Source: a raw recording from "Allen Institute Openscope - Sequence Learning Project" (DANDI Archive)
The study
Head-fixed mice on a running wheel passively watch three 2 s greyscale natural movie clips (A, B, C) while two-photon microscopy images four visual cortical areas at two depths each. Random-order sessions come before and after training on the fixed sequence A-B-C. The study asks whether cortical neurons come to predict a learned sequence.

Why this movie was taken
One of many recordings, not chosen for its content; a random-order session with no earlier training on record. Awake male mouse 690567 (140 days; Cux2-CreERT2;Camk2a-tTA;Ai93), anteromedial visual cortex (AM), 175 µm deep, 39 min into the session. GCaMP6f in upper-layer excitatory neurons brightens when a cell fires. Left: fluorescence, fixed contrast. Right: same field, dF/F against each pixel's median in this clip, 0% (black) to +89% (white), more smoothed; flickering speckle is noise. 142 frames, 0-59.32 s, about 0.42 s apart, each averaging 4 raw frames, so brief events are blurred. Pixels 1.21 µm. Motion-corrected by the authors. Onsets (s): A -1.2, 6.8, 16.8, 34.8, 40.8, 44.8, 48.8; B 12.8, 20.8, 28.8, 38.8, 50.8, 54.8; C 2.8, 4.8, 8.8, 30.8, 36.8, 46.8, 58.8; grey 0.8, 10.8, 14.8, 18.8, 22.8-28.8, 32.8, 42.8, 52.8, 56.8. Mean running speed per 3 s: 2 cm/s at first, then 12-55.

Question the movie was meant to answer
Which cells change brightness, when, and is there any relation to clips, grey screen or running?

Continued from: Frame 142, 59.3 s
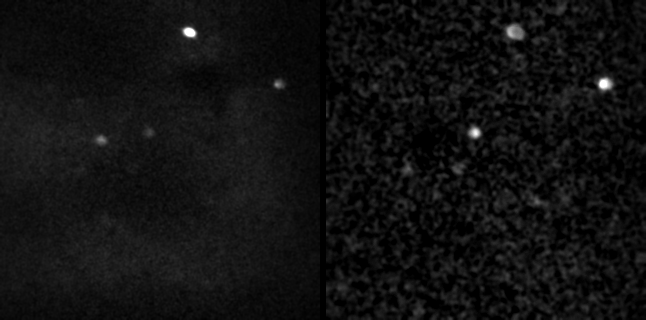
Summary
Layer 2/3 excitatory neurons of AM receive visual and cortical input, while inhibition is known to keep their firing sparse. Spiking admits calcium, which brightens GCaMP6f and then clears. Throughout the minute only a few somata were raised at once, and they changed with the stimulus. A low soma was active in all seven As (0.0, 7.6, 17.7, 35.8, 41.6, 45.4 and 49.6 s) and a lower-right companion in the last six. Two others, below centre and on the right, followed about 0.4 s later (8.0, 18.1, 36.2, 42.1, 46.3 and 50.1 s). An upper-left neuron fired as B ended in all six showings (14.7, 22.7, 30.7, 40.8, 53.0 and 56.8 s), and a bottom-edge neuron 1.4-1.6 s into five of six (14.3, 22.3, 30.3, 52.2 and 56.4 s). At 40.4 s a different neuron fired and the bottom-edge one did not. The mid-left, top and upper-right neurons had longer events in changing combinations, often in grey (11.4, 23.6, 53.4 and 57.2 s), with calcium reaching fine processes.

The somata at 50.9 s are neighbours of the two late-B neurons, not the same cells.

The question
The movie answers it largely for clips. The A group and the two late-B neurons recurred after different preceding stimuli. The upper-left neuron fired whether grey, C or A came next, so it is not a grey cell. Weaker C candidates are a lower-margin soma about 1 s into C (3.8, 9.7, 31.6 and 47.5 s) and a small spot below the top neuron late in C (32.4, 38.3 and 48.4 s).

Grey is a looser relation. The top neuron brightened with its process soon after grey began in five of nine grey spells (0.8, 10.8, 42.8, 52.8 and 56.8 s) and seldom early in a clip. The upper-right neuron rose strongly in four of those five. The mid-left neuron fired in grey and in A.

Running is only partly testable, because the mouse ran almost throughout. The low soma responded near standstill (0.0 s), at about 12 cm/s (35.8 s) and during fast running, so speed is not its driver.

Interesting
1. Different moments of a clip recruit different cells. In A the low pair leads and the below-centre and right cells follow; in B the bottom-edge neuron precedes the upper-left one. In other work nearly all recorded mouse thalamic and visual cortical neurons, including AM, fired in particular movie segments, and such tuning held in immobile mice (PMC10619982). I am confident of the order, not of the features. Reordering or freezing clip frames would test it, and would separate a response to B's last images from one to its offset.

2. Grey-period events involve shifting groups. The mid-left neuron fired twice in one grey screen (23.6 and 28.6 s), and a soma to its right rose repeatedly in grey (20.6, 26.1, 28.2, 43.8 and 58.5 s). The top neuron lost about half its fluorescence from 32 to 40 s, then recovered at 43.3 s, so its bright baseline probably reflects tonic firing. This could be internally generated activity or arousal. Long grey recordings with pupil and running traces would help.

3. The field-wide changes are almost certainly screen light. The whole field, dim margins included, followed each clip's own course by equal absolute amounts: up 0.5-0.7 s into B, down late in every clip, level in grey. Another area of this mouse showed the same course while it stood still. A small neuropil response could hide beneath. Playing clips with the laser off would measure the leak.

